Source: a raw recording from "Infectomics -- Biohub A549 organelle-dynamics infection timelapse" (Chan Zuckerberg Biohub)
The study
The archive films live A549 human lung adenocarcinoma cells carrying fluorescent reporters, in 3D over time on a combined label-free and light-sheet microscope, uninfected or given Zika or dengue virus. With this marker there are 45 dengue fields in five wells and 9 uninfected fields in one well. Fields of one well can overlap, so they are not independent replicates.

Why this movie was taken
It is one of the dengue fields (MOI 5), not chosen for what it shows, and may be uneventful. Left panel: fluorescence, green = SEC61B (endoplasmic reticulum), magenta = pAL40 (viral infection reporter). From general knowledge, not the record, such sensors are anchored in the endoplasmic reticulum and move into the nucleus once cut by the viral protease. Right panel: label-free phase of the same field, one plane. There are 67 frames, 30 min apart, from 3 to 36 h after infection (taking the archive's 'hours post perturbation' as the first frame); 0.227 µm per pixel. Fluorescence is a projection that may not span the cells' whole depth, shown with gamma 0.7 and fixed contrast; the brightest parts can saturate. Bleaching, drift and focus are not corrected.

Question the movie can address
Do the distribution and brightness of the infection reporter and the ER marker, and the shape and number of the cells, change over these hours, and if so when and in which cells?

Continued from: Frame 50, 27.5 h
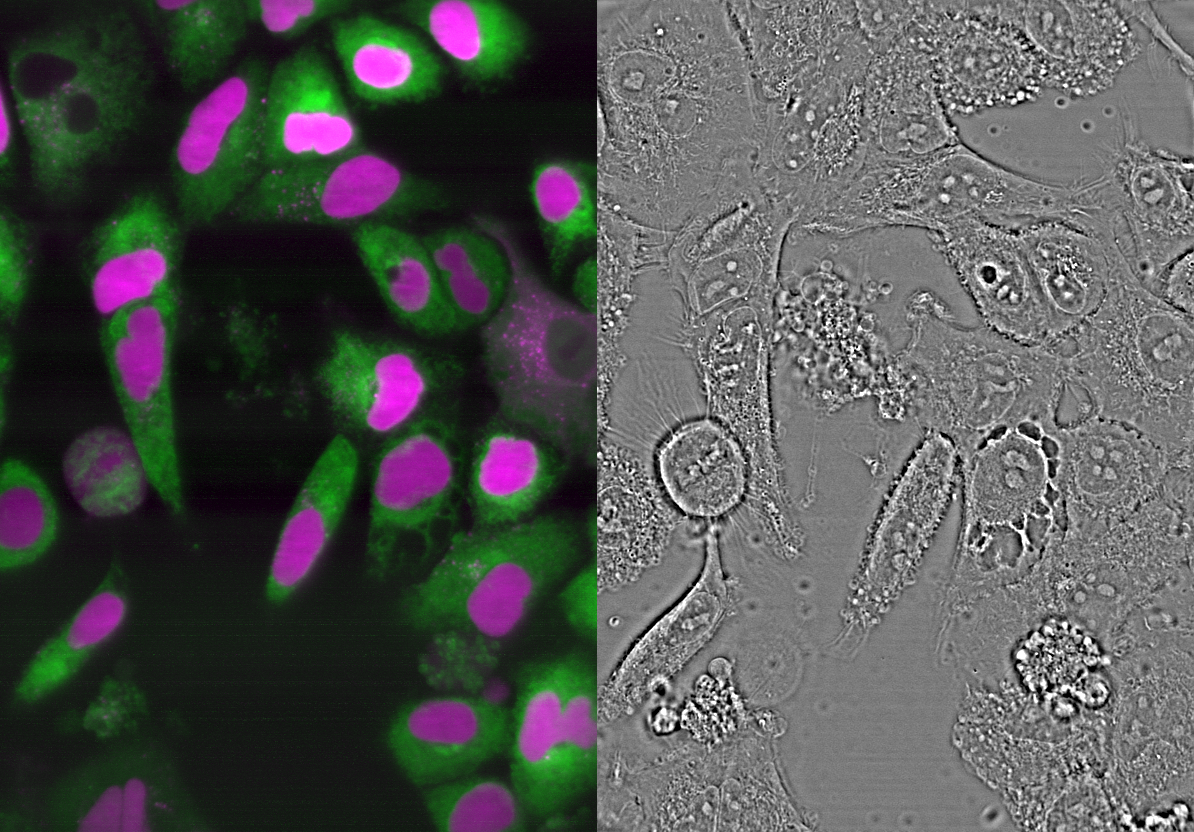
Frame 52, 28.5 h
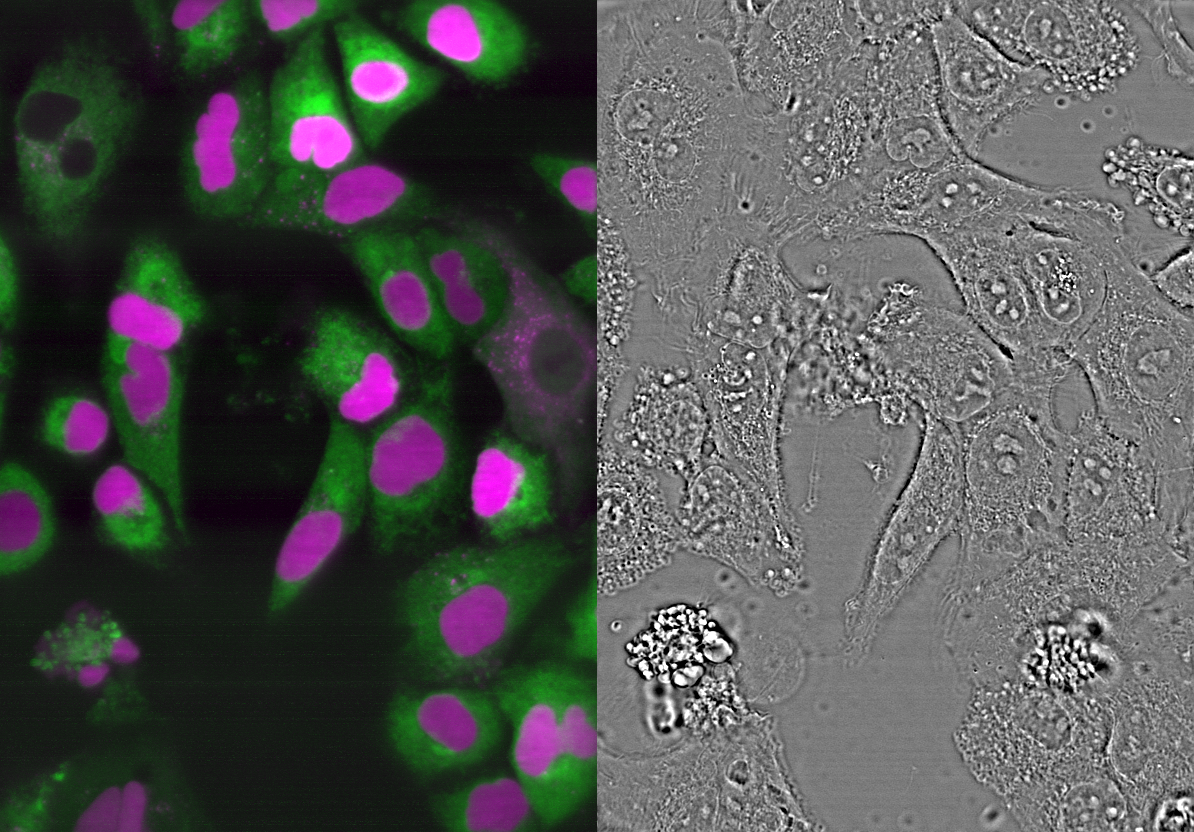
The metaphase-like left cell completes division, while its spindle-shaped neighbour dies. By 28 h two spreading daughters have small nuclei with reporter still hazing their cytoplasm; by 28.5 h the nuclei are full and the haze has cleared, again fitting rapid re-import.

The spindle cell collapses into blebs by 28 h, yet its reporter remains in one compact body, probably the condensed nucleus. By 28.5 h that signal is split among smaller bodies beside SEC61B-rich fragments, suggesting apoptotic nuclear fragmentation. Reporter loss can therefore lag behind blebbing. The island remnant has lost almost all SEC61B within about an hour of collapsing, while its debris stays refractile, so it has probably ruptured.

The vacuolated cell recovers: its marginal compartments shrink by 28.5 h as it flattens, with its nucleus still filled. The vacuole notching its neighbour's nucleus also disappears, and the nucleus smooths. Vacuolation is thus reversible and a poor predictor of death. The top-left and right-edge nuclei stay dark.

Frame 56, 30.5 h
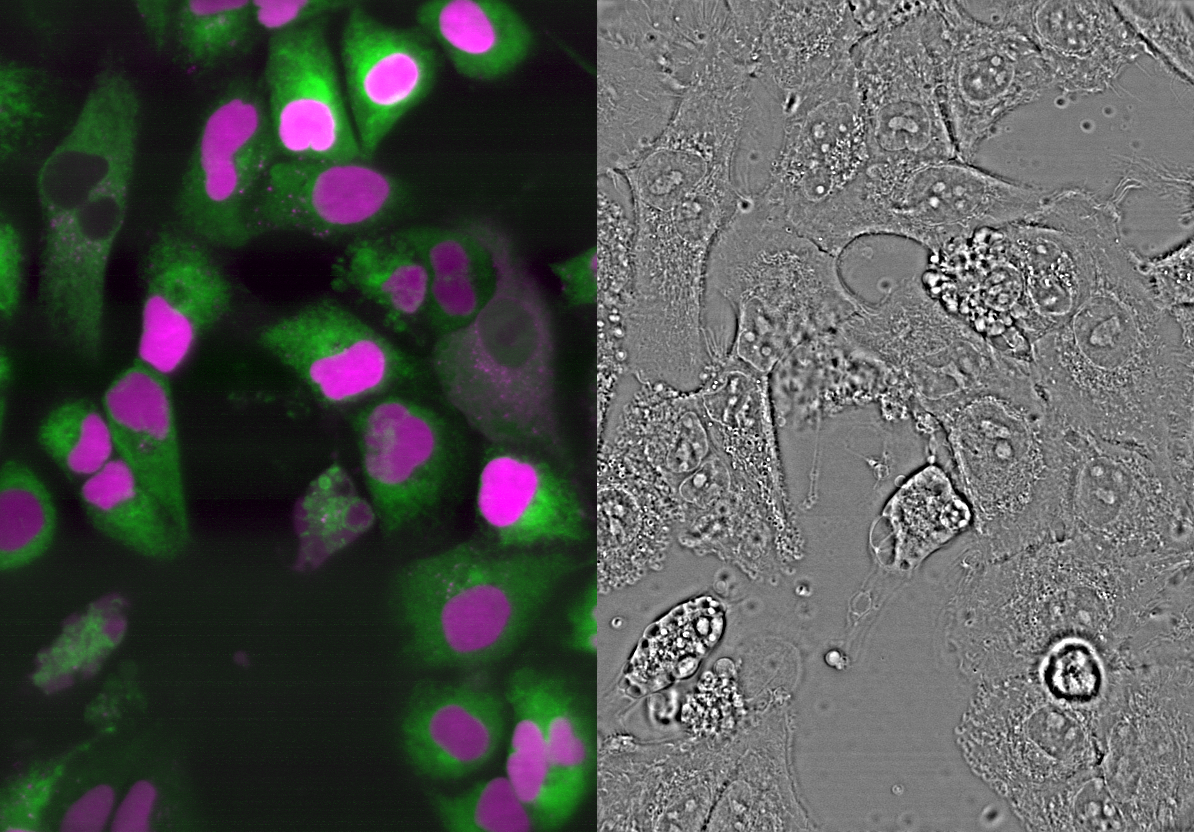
Two more switched cells die, and they capture different stages of the same process. The tapered cell at the gap, flat with a filled nucleus at 28.5 h, is a blebbing cluster by 29 h with most of its reporter gone. It is the sister of the spindle cell that collapsed an hour earlier, both born at about 13.5 h, which hints that shared history, perhaps infection inherited from one mother, sets the time of death. By 30–30.5 h its SEC61B is confined to its core, weak reporter fills ER-poor blebs, and these merge inside a smooth, swollen outline. That fits soluble fragment spreading as apoptotic blebbing gives way to membrane failure. The spindle cell's remnant swells similarly as its SEC61B dims.

The left cell of the pair is intact at 30 h but blebbing by 30.5 h, with a shrunken, mottled nucleus that still holds reporter, so nuclear condensation can precede its loss. This cell's vacuole had resolved by 28.5 h; recovery from vacuolation therefore does not guarantee survival.

The top-left binucleate cell narrows and stays dark. In the right-edge cell, haze and puncta fade until the nucleus hardly contrasts, but nuclear signal does not rise, so this is loss of cytoplasmic signal, perhaps by thinning, rather than import.

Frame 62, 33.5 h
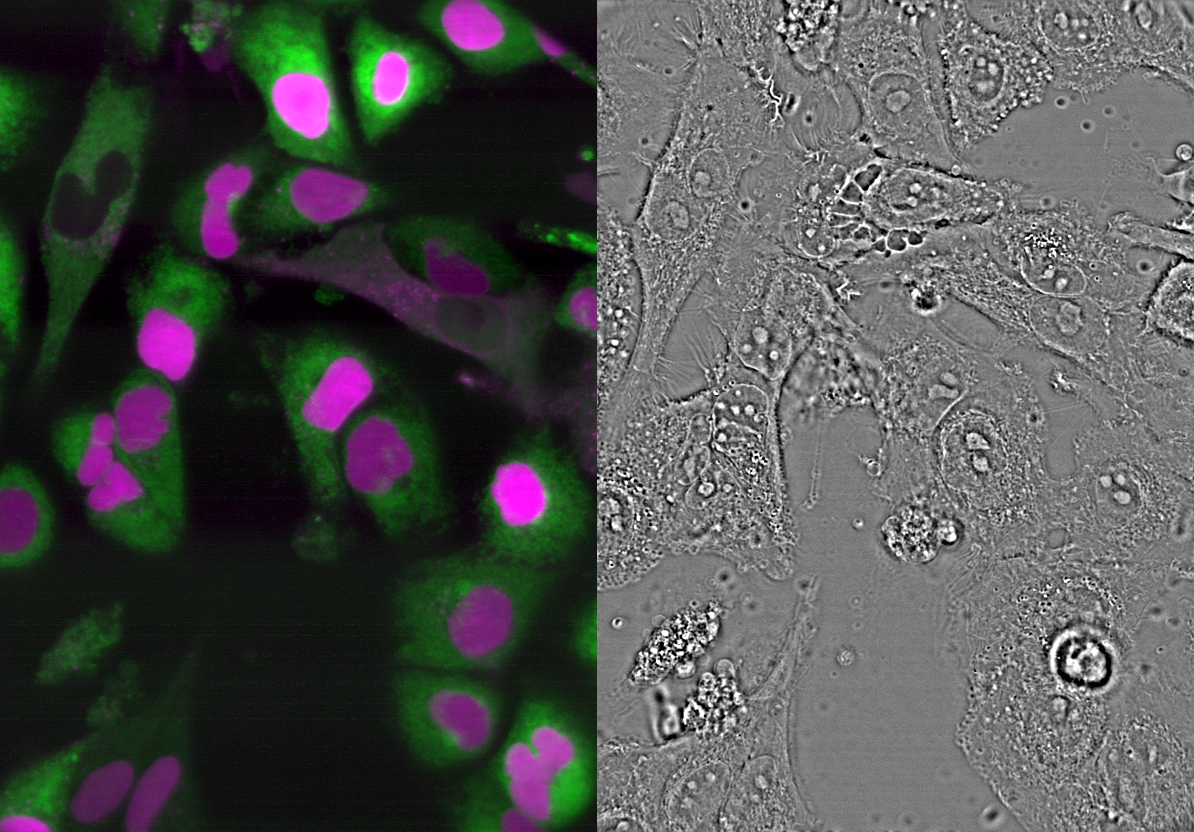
Three dying cells empty their reporter as apoptotic remnants break down. At 30.5 h the tapered cell and the spindle cell are swollen bodies with weak reporter; by 31 h both are granular and have lost it, while SEC61B lingers and then fades, as expected if rupture releases soluble protein before membrane. The left cell of the pair loses its mottled nucleus's reporter by 31 h and shrinks to a scrap by 32 h, either detaching or being engulfed. A further switched cell at the top edge collapses into blebs by 31 h. No followed cell clearly divides.

The right-edge non-switched cell sends a long process into the vacated space from about 31.5 h, reaching the cell with the bent, two-lobed nucleus above the gap by 33.5 h. It keeps cytoplasmic haze and a dark nucleus, so the fading at 30.5 h did not herald import. The top-left cell's dark nuclei press together.

Between that bent-nucleus cell and its oval-nucleus neighbour, a fine lace of clear compartments appears at about 32 h and coarsens into larger chambers by 33.5 h, perhaps swelling vacuoles or gaps between retracting edges; both nuclei stay filled.

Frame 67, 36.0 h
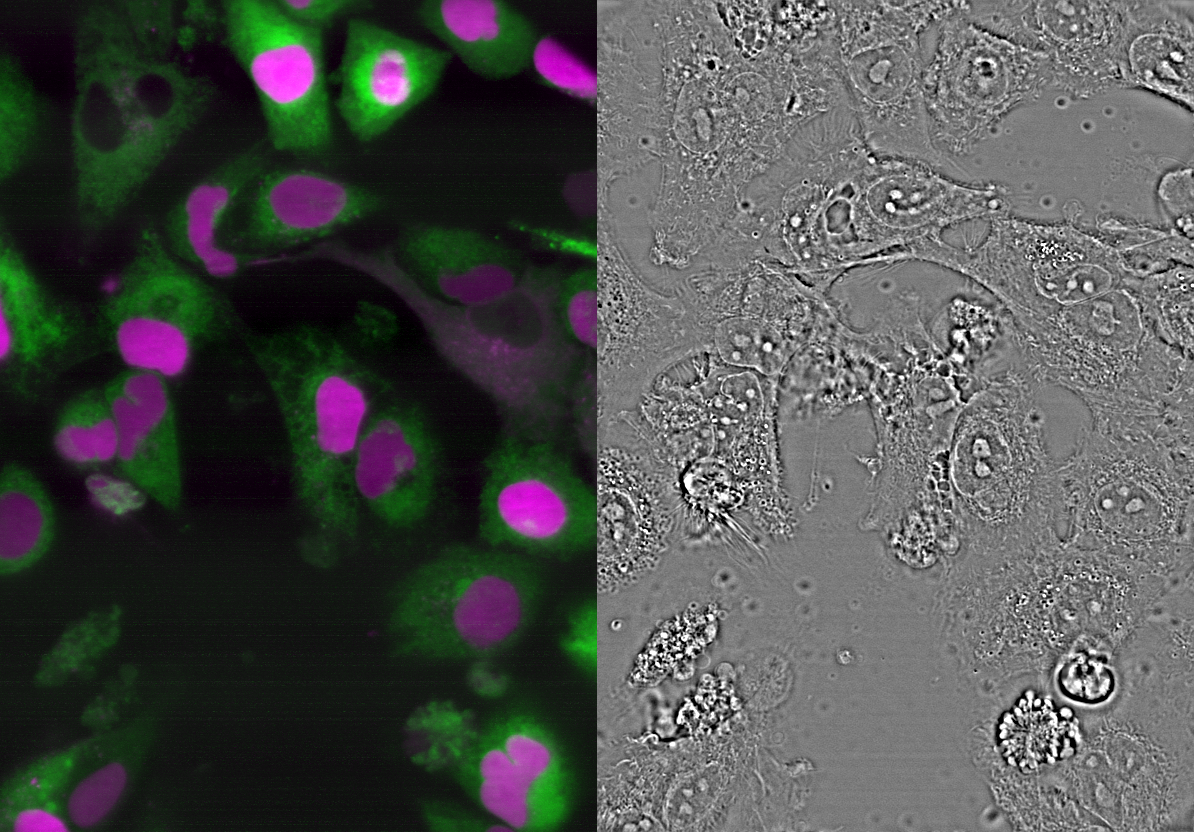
Three more switched cells die as the film ends, again abruptly. One of the paired bottom-left cells loses its filled nucleus by 34 h, leaving refractile blebs at the field edge. A cell in the left cluster collapses onto retraction fibres by 35.5 h; its reporter spreads over SEC61B in the shrunken body, with a compact nuclear remnant that dwindles by 36 h. A lower-right cell, flat at 35 h, is blebbing by 35.5 h with one small reporter body, gone by 36 h. This fits apoptosis with soluble fragment escaping before ER membrane.

The compartments beside the bent-nucleus cell reduce to one or two without either nucleus emptying. SEC61B turns lacy in the upper cell of the central pair, where clear compartments open along its margin; thinning or stress could explain this.

The top-left cell retracts its tail and spreads, its nuclei still dark, and the right-edge process thins to an arc beside its dark nucleus. All clear deaths among followed cells were in switched cells. Two uninfected fields from the dataset show no filled nuclei and no such blebbing collapse, and cells there cover ever more of the view, so infection is the likeliest cause of both switching and death, although few cells here stayed unswitched and no viral protein was stained.

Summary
Dengue makes its proteins at the ER, where its protease helps cut the viral polyprotein. An ER-anchored sensor cut by that protease should release a fragment into the nucleus. At 3 h, A549 nuclei were darker than the reporter-bearing cytoplasm. After ambiguous early gains, nuclear reporter rose convincingly in many cells from about 7.5–9 h, close to the 8 h onset of a similar sensor in dengue-infected U2OS cells [PMC9640912]. Recruitment continued cell by cell until about 20–22 h, leaving two followed cells unswitched at 36 h, one of them a poor reporter expresser.

Switched cells kept dividing until about 28 h, including a late one within about 4 h of its switch. Reporter dispersed at mitosis and largely refilled daughter nuclei within 30–60 min, as expected of a soluble, importable fragment. From 22.5 h, switched cells died abruptly, beginning with the central binucleate cell. They blebbed, lost reporter and then fragmented or swelled, probably by apoptosis followed by rupture. After 30 h, deaths continued and no clear division was followed.

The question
Largely answered. Reporter distribution clearly changes: nuclei are dark at 3 h, most are filled by 13.5 h, and the last cells switch by 22 h. In two uninfected fields of the dataset nuclei stay darker than cytoplasm throughout, so leak, ageing or imaging does not explain the switch. Nuclear brightness rises, but saturation and projection prevent exact comparison. SEC61B around nuclei falls to roughly half by 25 h here and in an uninfected field alike, so bleaching or spreading suffices. The ER expansion reported in U2OS cells [PMC9640912] is not detected. Cells crawl, round and divide from about 8 to 28.5 h; deaths begin at 22.5 h, and the area they cover shrinks from about 55% of the view at 20.5 h to 36% at the end. In the uninfected fields coverage keeps growing and no blebbing collapse was seen. Infection is therefore the likeliest cause of switching and killing, though without a viral stain or protease inhibitor the link to viral protease in each cell is inferred.

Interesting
Reporter puncta become scarce, but this is not part of the switch: their density falls to about a quarter by 20.5 h here and to a fifth to a third in uninfected fields. Turnover, dilution or bleaching is likelier than cutting. The matching decline is fairly sure, its cause uncertain; lysosome labelling and a lower light dose would test it.

Vacuoles may be of two kinds. Large ones beside the binucleate cell's nuclei swell and collapse within 30–90 min, and an uninfected binucleate cell makes similar ones and lives, so they need no virus. Lacy chambers along cell margins after about 25 h appear here and in a second dengue well but not in the uninfected frames examined, so they may be infection-related stress or edge retraction. More uninfected fields, fluid dextran and endolysosome markers would help.

Dying cells usually lose reporter before SEC61B, perhaps because soluble protein leaks before ER membrane breaks up. The order is fairly sure across several deaths, although some cells kept condensed nuclear reporter for a while. Two sisters born at 13.5 h died within an hour of each other, which could reflect inherited infection or chance. Caspase sensors, a membrane-impermeant dye and more tracked sister pairs could separate these.

